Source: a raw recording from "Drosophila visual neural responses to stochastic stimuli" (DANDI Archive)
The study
The authors image neurons of the motion-detection circuit in the optic lobe of living fruit flies during visual stimulation. They alter ion channel expression in single cell types to ask how the timing of excitatory and inhibitory inputs relates to the speed tuning of the direction-selective T4 (light edges) and T5 (dark edges) cells.

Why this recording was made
It is one of many, not chosen for what it shows, and may be uneventful. Going by its label, this female is a genetic control: slo (potassium channel) RNAi transgene, no target cell type. T4 and T5 express GCaMP6f, brighter when calcium rises; two-photon, 930 nm. Left: fluorescence. Right: dF/F against each pixel's 25th percentile in the clip, black -37.4%, white +210.9%, dim pixels damped. The clip covers 0-59.69 s, raw frames 1-780 of 12762, 4 averaged per frame (about 0.31 s), assuming 13 Hz (the series header's 3 Hz is taken as an error). Scale and stimulus times are not recorded. Stored frames appear already motion-corrected, so black margins and jumps can occur; bleaching is uncorrected. Stripes or uniform flicker are probably stray stimulus light. The view may be rotated or mirrored; no structures are labelled.
Question for this recording: does calcium in T4 and T5 change during the session's first minute, and if so where and when?

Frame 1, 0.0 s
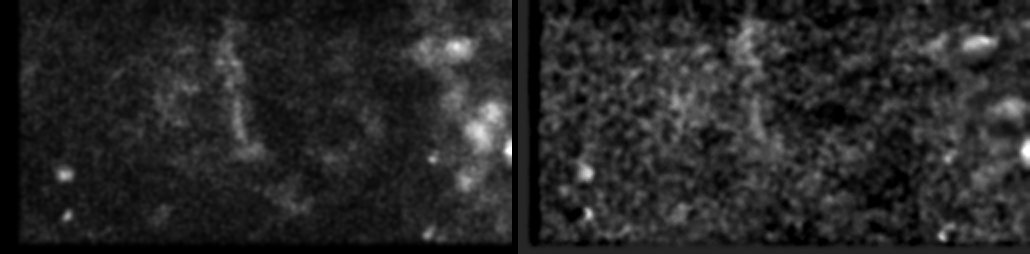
T4 and T5 neurons compute the direction of moving light and dark edges, respectively. Anatomy from other work places T4 dendrites in the innermost medulla layer and T5 dendrites in the outermost lobula layer; both send axons to the lobula plate, where four layers each represent one direction. Each dendrite compares excitatory and inhibitory inputs arriving with different delays, so motion in the preferred direction depolarizes the cell and opens calcium channels, which GCaMP6f reports. The study alters channels such as slo, a calcium-activated potassium channel, to shift that timing; with no cell type targeted, this fly should have a normal circuit.

At the outset, the expressing neurites appear mostly at low calcium. Baseline GCaMP6f outlines a narrow strip of neuropil, probably a band of T4/T5 terminals or dendrites, with fainter processes around it. The strip sits modestly above its own baseline, which may be weak activity or simply fluorescence not yet bleached. The large bright bodies to one side could be somata or autofluorescent tissue; their paired bright and dark edges in dF/F suggest displacement rather than calcium entry. One frame cannot establish a response, and the stimulus state is unknown.

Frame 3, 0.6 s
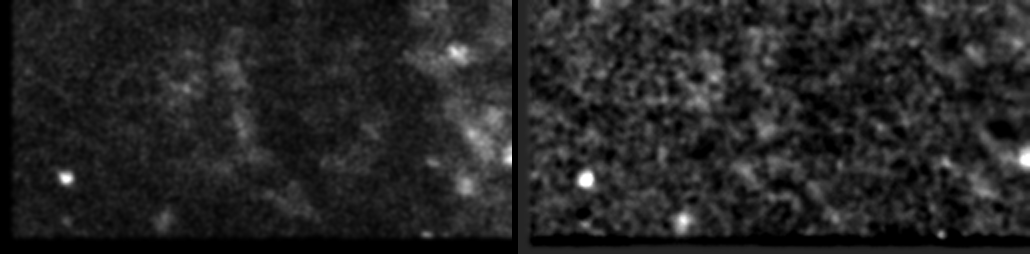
The T4/T5 neurites give no clear calcium response over this interval; the brain itself is probably moving through the focal plane. GCaMP6f in the narrow strip of neuropil dims over about 0.6 s and loses most of its slight elevation. GCaMP6f clears quickly enough for this to be the end of weak activity. However, the large bodies at the side dim too, while one compact spot on the opposite side brightens by 0.3 s and stays bright, and its close neighbour fades. The shifting margins show that motion correction is at work, but it cannot restore structures that move up or down out of focus. Opposite changes in neighbouring spots fit that better than a shared visual input.

The diffuse patch beside the strip stays slightly raised, barely above noise. A second small spot brightens only at 0.6 s; it could be a single active neurite or terminal, or a structure moving into focus.

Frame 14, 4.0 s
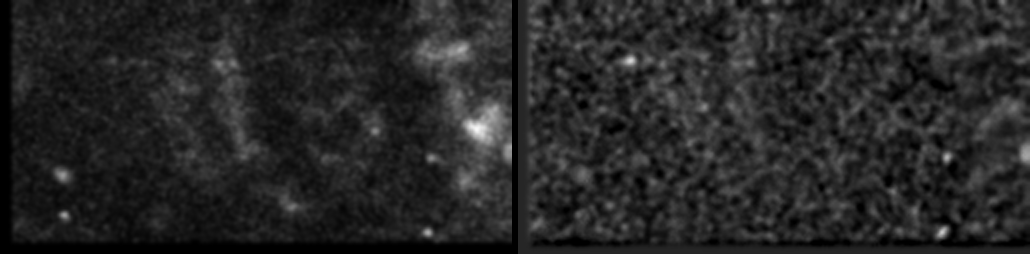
The T4/T5 neurites still show no clear calcium response, and the brain appears to be settling back toward a focal plane nearer its starting one. The compact spot that brightened at the outset fades from about 2.5 s, while the close neighbour it had replaced returns by 2.8 s and strengthens. This reversal strengthens the case for tissue moving through focus, perhaps with the fly's own muscle or gut movements. The second small spot, left open earlier as a possible active neurite, fades over the same period, so it was probably displaced too.

The diffuse patch beside the strip loses its slight elevation by about 2.5 s. GCaMP6f decay could account for that, but so could defocus. The strip dims until 1.8 s, then becomes more distinct by 4.0 s, yet its dF/F barely exceeds the surrounding noise. The large bodies to the side brighten as well, which fits refocusing better than a response confined to T4/T5 neurites.

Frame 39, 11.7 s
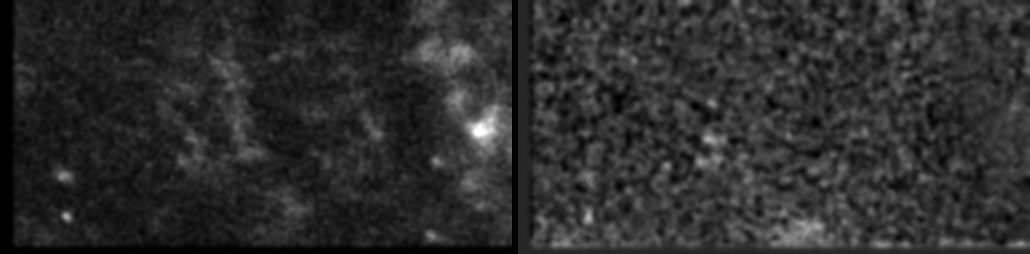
The T4/T5 neurites stay near baseline for most of this interval, then a few beside the main strip probably begin a small, local calcium rise as the fly's visual scene brightens. From about 9 s the whole field gains an even background glow, best explained as light leaking from the stimulus screen. In other work T4 cells respond to moving brightness increments and T5 cells to decrements (PMC5582866), so a brightening screen should favour T4. GCaMP6f at one point at the lower end of the fainter band, alongside the strip, is up by about half by 10.2 s and spreads into a small cluster by 11.7 s, while the strip gains no more than the background does. Each T4 or T5 cell samples only a small part of visual space, so a few active dendrites or terminals are plausible. A faint spot had already come and gone nearby at 6.5 s, however.

At 11.7 s a patch near the lower margin also rises, well above its noise. The tissue edges hold still as it does so, which favours calcium over displacement. Isolated compact spots keep flickering independently, without the shared timing expected from a common stimulus.

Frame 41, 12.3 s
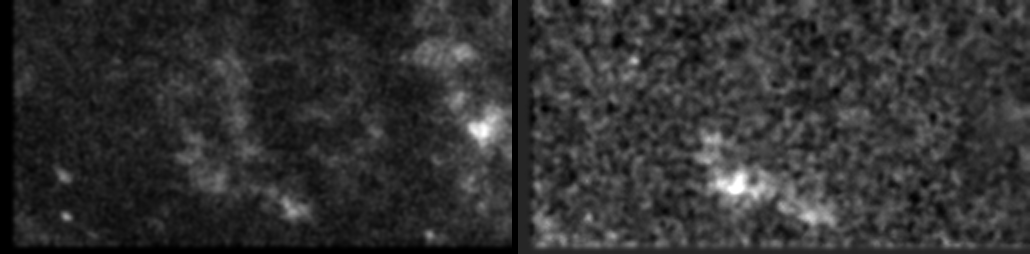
A group of T4/T5 neurites undergoes a calcium rise here, the strongest response so far, probably as a light edge crosses their part of visual space. GCaMP6f is raised first in the patch near the lower margin, at 11.7 s. By 12.0 s neurites just beyond the strip's lower end and a middle patch nearer the band have joined it. By 12.3 s the margin patch is back at rest while the middle patch climbs to about 1.6 times its baseline above that baseline. Activity therefore runs inward from the lower margin toward the band. Neighbouring T4/T5 cells view neighbouring points in space, so a travelling edge would excite them in such an order.

The background glow keeps growing through these frames, but it adds equally everywhere and cannot produce a confined band. The tissue edges, the large bodies and the compact spots stay steady, so movement explains little of it, and the main strip gains little beyond the glow. In other control flies of this dataset, the glow rises and T4/T5 activity erupts at the same stage of the session, which argues for visual drive over chance firing. Which way the edge moves in the fly's visual field is unknown.

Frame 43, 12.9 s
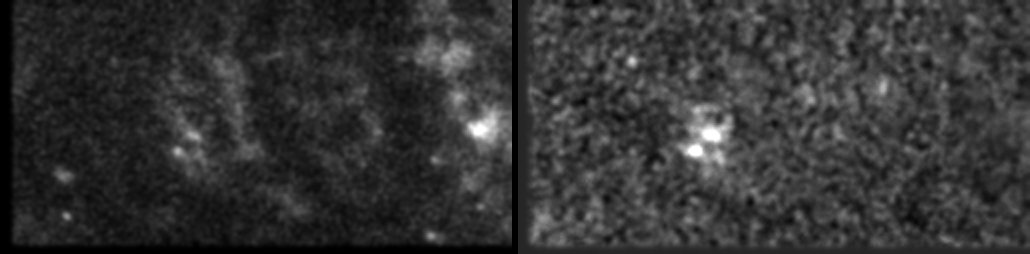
Calcium activity in the T4/T5 neurites moves on up the fainter band, which fits a moving edge exciting successive points of the retinotopic map. GCaMP6f in the middle patch and in the neurites beyond the lower strip loses most of its rise by 12.6 s. Meanwhile neurites farther up the band, beside the lower strip, brighten, and by 12.9 s two compact spots dominate, each nearly tripling its baseline fluorescence. They could be individual terminals or dendritic branches, or small groups of them. The order continues the one that began at the lower margin, so the same wave of drive probably passes through all three groups.

Focus drift does not explain this, because the tissue edges move very little and the strip, large bodies and spots remain steady. The rapid loss is plausible for GCaMP6f once calcium entry stops. The strip's near silence beside an active band could mean that the two belong to lobula plate layers tuned to different directions, but neither the layers nor the direction of motion is identified. Between the upper strip and the large bodies a few sites rise weakly at 12.9 s, above their noise, and may be the next to be driven.

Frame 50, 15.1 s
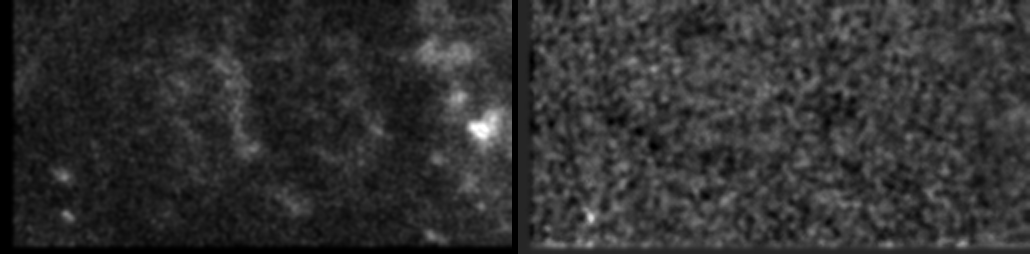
The active T4/T5 neurites return to rest, so the calcium event ends after roughly 1.5 to 2 s. The two dominant spots lose about 60% of their GCaMP6f rise within 0.3 s; a weak, diffuse rise remains around them at 13.2 s and is nearly gone by 13.5 s. Calcium entry has probably stopped, leaving pumps and buffers to clear the remainder. The fall is quicker than the half-decay of about 0.43 s reported for GCaMP6f in fly larval motor terminals after strong stimulation (PMC4846379). Other control flies in this dataset show similarly quick falls, however, so no displacement of the spots need be assumed.

Beyond the band, the weak rise between the upper strip and the large bodies lingers to 13.2 s and fades, so the wave may have reached there faintly before leaving this plane. Nothing recurs by 15.1 s, although the background glow stays high. Persistent brightness with no further activity is what cells tuned to moving edges should show, and a brief passage of drive fits better than a spontaneous burst. The compact spot near the lower corner flickers and strengthens by 15.1 s, but its history suggests displacement.

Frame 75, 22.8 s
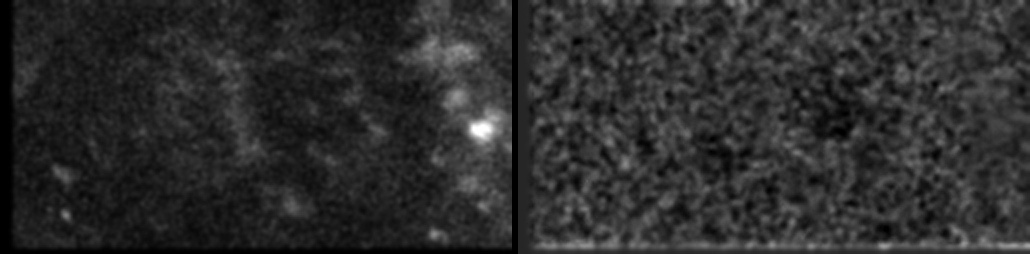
The T4/T5 neurites stay near resting calcium for these roughly 8 s, and the earlier rise in the fainter band does not recur in the frames. The background glow holds steady at first and begins to fall only from about 20 s, so the screen is probably bright but still for much of this time. T4 and T5 cells respond poorly to steady light, and GCaMP6f reports weak or subthreshold input poorly.

One compact spot, well away from the strip, flickers on and off against a very dim background until 18.5 s and then fades. It has done so since early in the recording, and no neighbour joins it, so it is probably a thin structure close to focus and not a response.

The strip becomes fainter by 22.8 s, and a small area beyond it dips below its baseline. Part of the strip's loss is simply the falling glow; a slight focus change or noise could supply the rest, and inhibition is not needed to explain it. The patch near the lower margin shows no rise. The compact spot near the lower corner loses its 15.1 s gain but flickers again, again fitting displacement.

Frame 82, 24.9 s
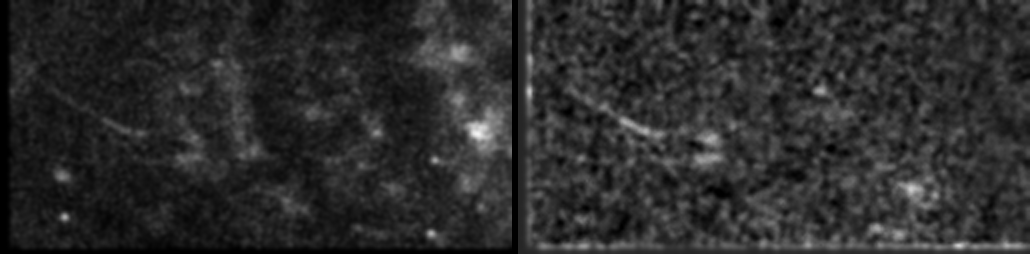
T4/T5 neurites beside the strip and near the large bodies brighten as the visual scene darkens, while a thin process probably slides into focus. The background glow, falling since about 20 s, drops fastest between 23.7 and 24.9 s. Dimming should favour T5, which responds to moving brightness decrements (PMC5582866), and other control flies of this dataset show brief T4/T5 activity at this stage. Here a patch below the large bodies brightens within 0.3 s at 24.0 s and stays raised, and two compact sites between the process and the lower strip appear at 24.9 s.

GCaMP6f faintly reveals the process at 24.0 s, on the side of the strip away from the large bodies, and it is strongest at 24.6 to 24.9 s. It points toward the compact sites, so it could be an axon supplying them, but the frames do not show that they connect. Depolarization would spread along a neurite far faster than this. The frame margin shifts over the same 0.6 s and the brightest large body dims, so focus drift is the likelier reason for the process and could also contribute to the sites. The strip shows no comparable rise.

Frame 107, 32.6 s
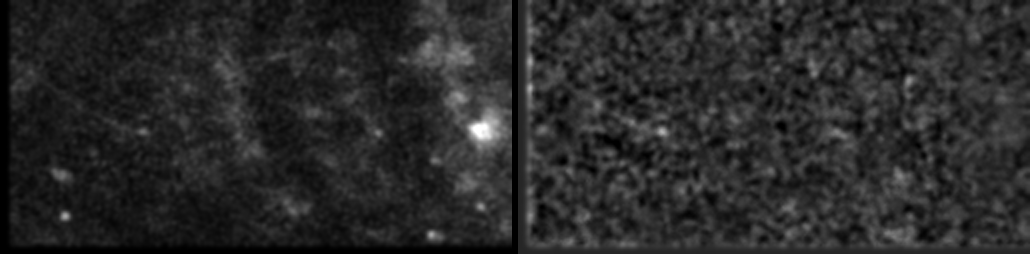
The brain probably settles into a slightly different focal plane and returns to it later, so most changes here show tissue coming into view, with a possible small calcium rise in the compact sites beside the lower strip. In those sites GCaMP6f strengthens into one curved patch around 26 s as the process fades, then declines over about 3 s. That is much slower than the one-second event at 12 to 13 s. A small curved neurite below the large bodies follows a similar course; the strip stays quiet.

The process is lost at 27.4 and 28.9 s, returns from 29.2 s after a small shift of the frame edge, and by 32.6 s leaves little but its near end. The compact sites and the neurite below the large bodies return with it, more weakly, near 30.5 s. The background glow is low and steady by then, so no visual change accompanies this second appearance. The same set of structures reappearing together points to a recurring depth more than to repeated firing. The compact sites were nearly twice as bright near 26 s, when the process was fainter, so some calcium entry after the dimming remains possible.

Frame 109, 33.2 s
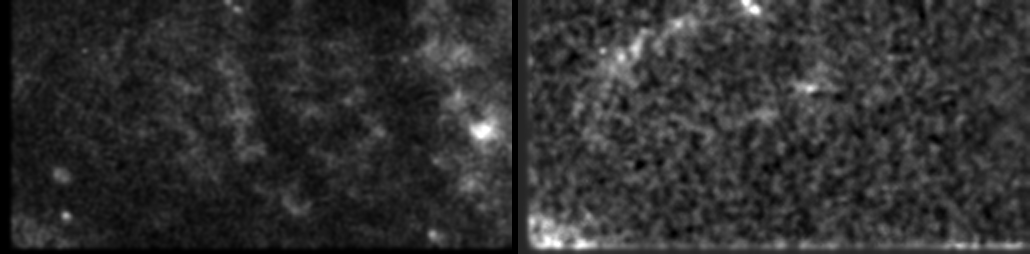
A curved row of T4/T5 neurites probably gains calcium here as the visual scene brightens again. The background glow, low and steady for several seconds, starts to climb between 32.6 and 33.2 s. GCaMP6f is near baseline along this arc at 32.9 s, then within 0.3 s rises in a patchy chain on the side of the strip away from the large bodies. An elongated site beside the strip and a diffuse patch at the lower corner brighten too; the corner patch gains more than twofold over the glow-corrected level. Neighbouring cells driven together could produce such a chain, because T4/T5 arbors are ordered retinotopically. A compact spot at the upper edge brightens first, at 32.9 s, so the drive may arrive from that side.

Movement contributes less than it might appear. The thin process is largely lost by 32.9 s, so the plane has changed slightly, but the frame edges shift by only about one recorded pixel and the paired spots, strip and large bodies stay nearly steady. This arc was not brought out by the earlier drifts. Other control flies of this dataset also become active at this stage of the session, which favours shared visual drive.

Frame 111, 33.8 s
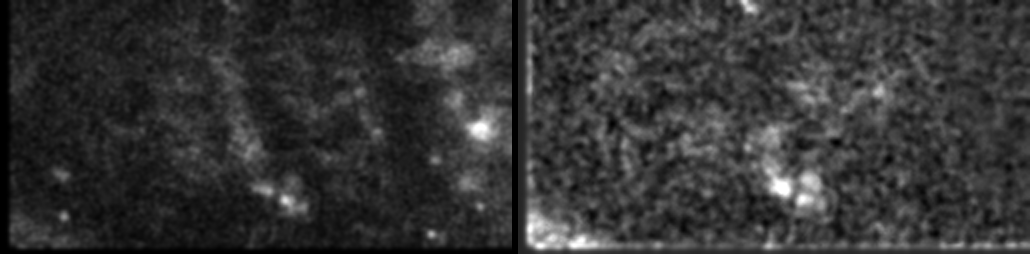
Calcium activity moves through the T4/T5 neurites over about 0.6 s, ending in a strong local rise just beyond the lower end of the strip. The arc weakens by 33.5 s as GCaMP6f brightens between the strip and the large bodies, in the band, and in the lower strip itself, which gains about 60%. By 33.8 s those sites begin to subside and a compact cluster, near baseline until now, becomes the strongest signal in the neuropil, led by its outer lobes. It overlaps arbors that rose modestly at 12.0 to 12.3 s, so the same neurites are probably driven again.

A moving edge crossing the retinotopic map would produce this order, here down the strip and outward, opposite to the inward path at 11.7 to 12.9 s. Other control flies of this dataset also show sweeps at these two stages; in two of them the paths are clearly reversed. That makes unrelated spontaneous events less likely. The lower strip's rise weakens my earlier suggestion that the strip and band prefer different directions, since the strip may simply have lacked drive before. The large bodies and paired spots stay steady, so movement plays little part, and the corner patch stays raised like the other active sites.

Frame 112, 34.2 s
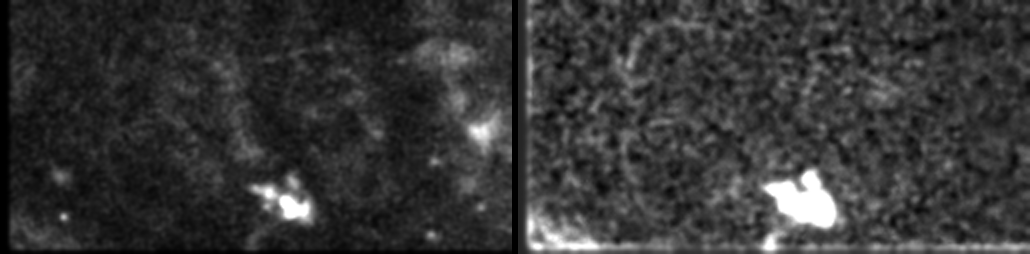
A small group of T4/T5 neurites, perhaps the arbors of one or a few cells, takes on a large calcium load, giving the clearest response so far. Within 0.3 s, GCaMP6f in the cluster beyond the lower strip climbs past the top of the dF/F range, to more than four times its baseline. Its raw fluorescence now rivals the large bodies, and it covers about twice the area of the brightest one. The lobed shape is sharply bounded, as expected if calcium enters a few strongly depolarized terminals or dendritic branches while their neighbours stay at rest. A short process toward the lower margin brightens too and could be their axon, though no continuous connection is visible.

Focus drift cannot account for such a rise, since the same lobes were already visible and the strip, large bodies and paired spots hold steady. The arc and lower strip fall most of the way back to baseline. Within the cluster the outer lobes led at 33.8 s and the part farther from the strip has now caught up, so activity is still advancing toward the lower margin. That continues the sweep down from the arc, and a moving edge remains the best explanation; the fluorescence alone cannot show its direction in space.

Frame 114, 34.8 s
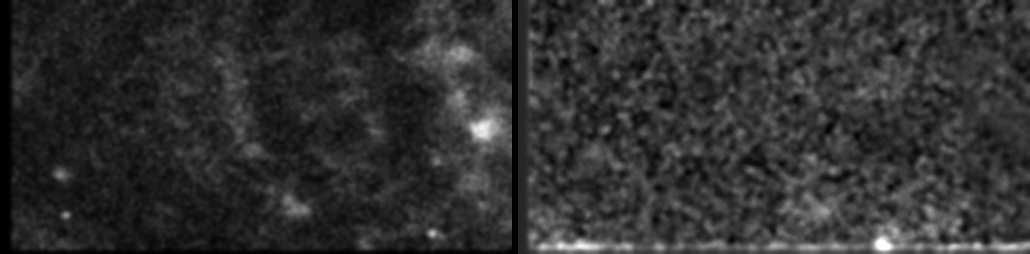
The strongly active T4/T5 arbor returns almost to rest within about 0.6 s, so its large calcium rise lasts only about a second from its appearance at 33.8 s. GCaMP6f falls first in the outer lobes, which rose first, and in the short process toward the lower margin. The core farther from the strip still holds about two thirds of its rise at 34.5 s and about 15% at 34.8 s. Pumps and buffers must clear calcium quickly once entry stops. Other control flies of this dataset show falls of similar speed, and the tissue edges, paired spots, strip and large bodies stay steady, so movement need not have sharpened the decline. The corner patch fades at the same time, as expected if it belonged to the same wave of activity.

A compact spot appears at the lower margin at 34.5 s, more than tripling its brightness in one step, and is still raised at 34.8 s. It lies farther along the path that ran from the arc through the lower strip to this arbor, so it is probably the next neurite driven. It sits close to the frame margin, but that margin barely moves as the spot appears.

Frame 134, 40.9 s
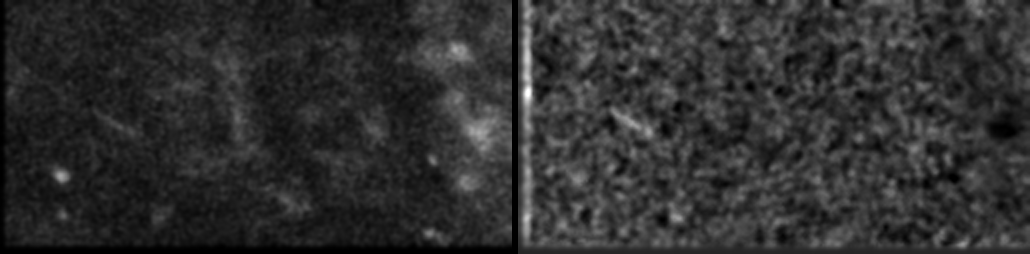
The T4/T5 neurites rest at low calcium for about 5 s, and then the brain shifts, bringing the thin process back into view. The arbor beyond the lower strip has no clear residual GCaMP6f rise by 35.7 s and does not fire again, although its lobes stay dimly visible. The spot at the lower margin has also gone by then. The background glow stays high throughout, so the screen is probably bright and still; this quiet then reflects a lack of moving edges and not a failure to respond.

By 40.9 s the thin process stands out along a short length, having been at background at 40.0 s. The brightest large body dims at the same moment, one of the paired compact spots strengthens as its neighbour fades, and the frame edge moves. Such opposite changes in separated structures fit a change of focal plane, so the process probably shows resting GCaMP6f rather than calcium entry. The cluster does not brighten with this shift, which supports its 34.2 s rise as real calcium, though displacements may differ.

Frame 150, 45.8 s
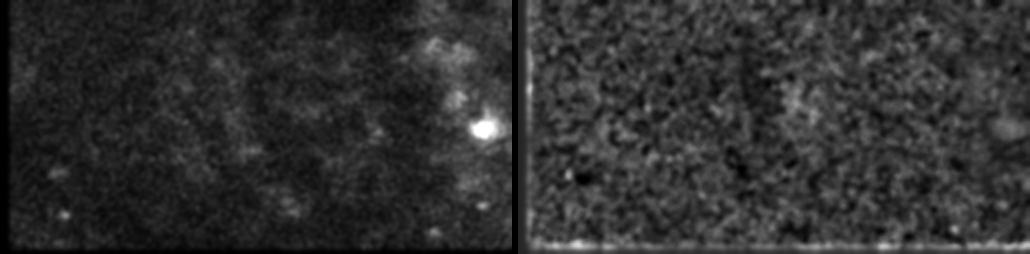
The T4/T5 neurites show no clear calcium response over these 5 s, and the brain probably moves to a different focal depth. The thin process is gone by 41.8 s, when a large shift of the frame edge marks substantial tissue movement, supporting the view that it had only drifted into focus. Afterwards, the upper of the paired compact spots fades while its lower neighbour persists and sharpens. The brightest large body recovers by 43.4 s and is brighter still at 45.8 s. Calcium could rise in a soma, but its gain alongside these exchanges fits refocusing better.

At 45.8 s GCaMP6f rises in a diffuse patch between the strip and the large bodies, clearly above that patch's own noise when averaged, while the strip dims slightly. Weak activity in several neurites could lift the patch. However, the brightest body jumps and the upper paired spot falls in the same frame, so changing depth remains at least as likely. The background glow has not yet dropped, so no visual change is evident. The arbor beyond the lower strip stays dim throughout, showing no repeat of its 34.2 s rise.

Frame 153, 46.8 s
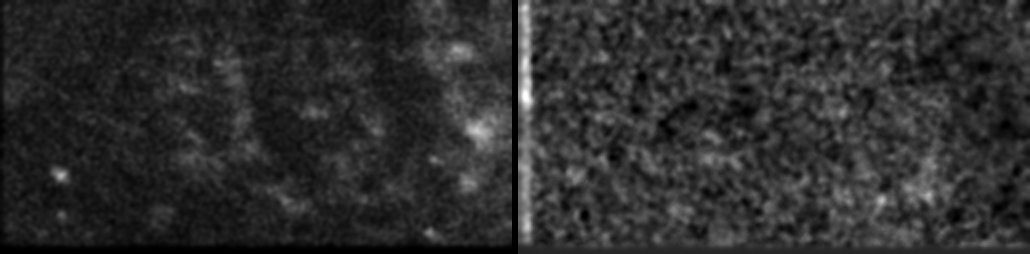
The T4/T5 neurites may begin a weak response as the visual scene darkens, but the brain moves to another focal depth at the same time and the two cannot be separated. The background glow starts to fall from 46.2 s. Other control flies of this dataset show brief activity around this stage, as expected if a dark edge drives T5 cells. Here the brightest large body loses about a quarter of its glow-corrected signal by 46.8 s, while the upper of the paired compact spots returns and its lower neighbour fades. This reverses the last exchange as the frame edge shifts again, so much of what changes is refocusing.

The diffuse patch between the strip and large bodies weakens gradually over this second. Small sites beside the lower strip, away from the large bodies, brighten within 0.3 s at 46.2 s, just before the large edge shift, and remain raised at 46.8 s. They are the better candidates for activity. A faint rise next to the large bodies appears at 46.8 s, at the height of the movement and while the bodies themselves dim, so displaced tissue is likelier there. The strip hardly rises above its baseline.

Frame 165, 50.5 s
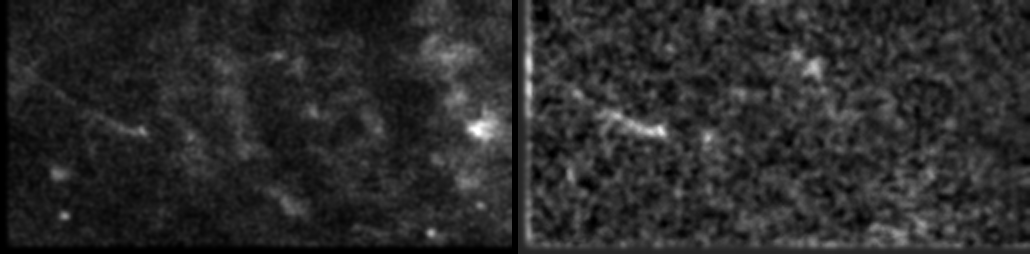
The brain most likely shifts depth again, bringing the thin process back into view without a clear calcium response in the T4/T5 neurites. The process is absent at 48.0 s, emerges along much of its visible length by 48.6 s, reaches a plateau by 48.9 s and stays bright to 50.5 s. Meanwhile the upper paired spot fades, its lower neighbour sharpens, the brightest large body recovers and the frame edge moves back, all fitting refocusing. A steady plateau also differs from the brief rises at 12 and 34 s. The background glow is falling to its low level, and in another control fly a similar process flashes at this stage, but only for about a second. Some calcium in the process is therefore possible but not needed.

Small sites beside the lower strip are already raised at 48.0 s, before the process appears, and brighten a little more with it without subsiding. A compact site between the upper strip and the large bodies appears with the process and also persists. The same sites were brought out together with the process at 29 to 32 s, when the light was steady, which favours a shared focal plane. The strip itself gains little, and the 34.2 s arbor stays quiet.

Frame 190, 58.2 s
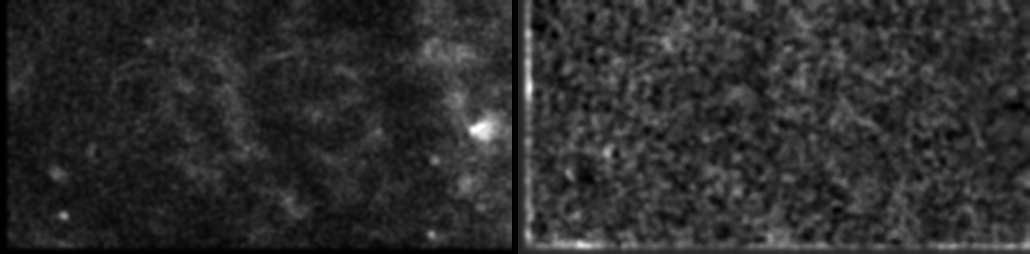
The brain drifts slowly out of the plane that holds the thin process, and the compact T4/T5 sites beside the lower strip give at most a small extra calcium rise. These sites are already raised at 50.5 s; GCaMP6f there spreads from one spot into a curved patch by 51.7 s, about a quarter above its earlier rise, while the process holds or slightly weakens. That mismatch favours some local activity, as does the similar shape seen near 26 s. The background glow is low and steady, however, and other control flies are quiet at this stage, so no visual cause is evident, and slight refocusing could contribute.

The process and the site between the upper strip and large bodies fade together, each at about half by 54 s, and the site is gone by 55 s while the process lingers faintly. This shared decline over several seconds is far slower than GCaMP6f clearance and fits drift. A patch below the large bodies brightens abruptly at 54.2 s and fades over about 1.5 s; a brief local event is possible there.

From 56.6 s the glow begins to climb. By 58.2 s faint curved fibres emerge near the upper strip with little dF/F rise, probably resting neurites in a new plane. The 34.2 s arbor shows no repeat.

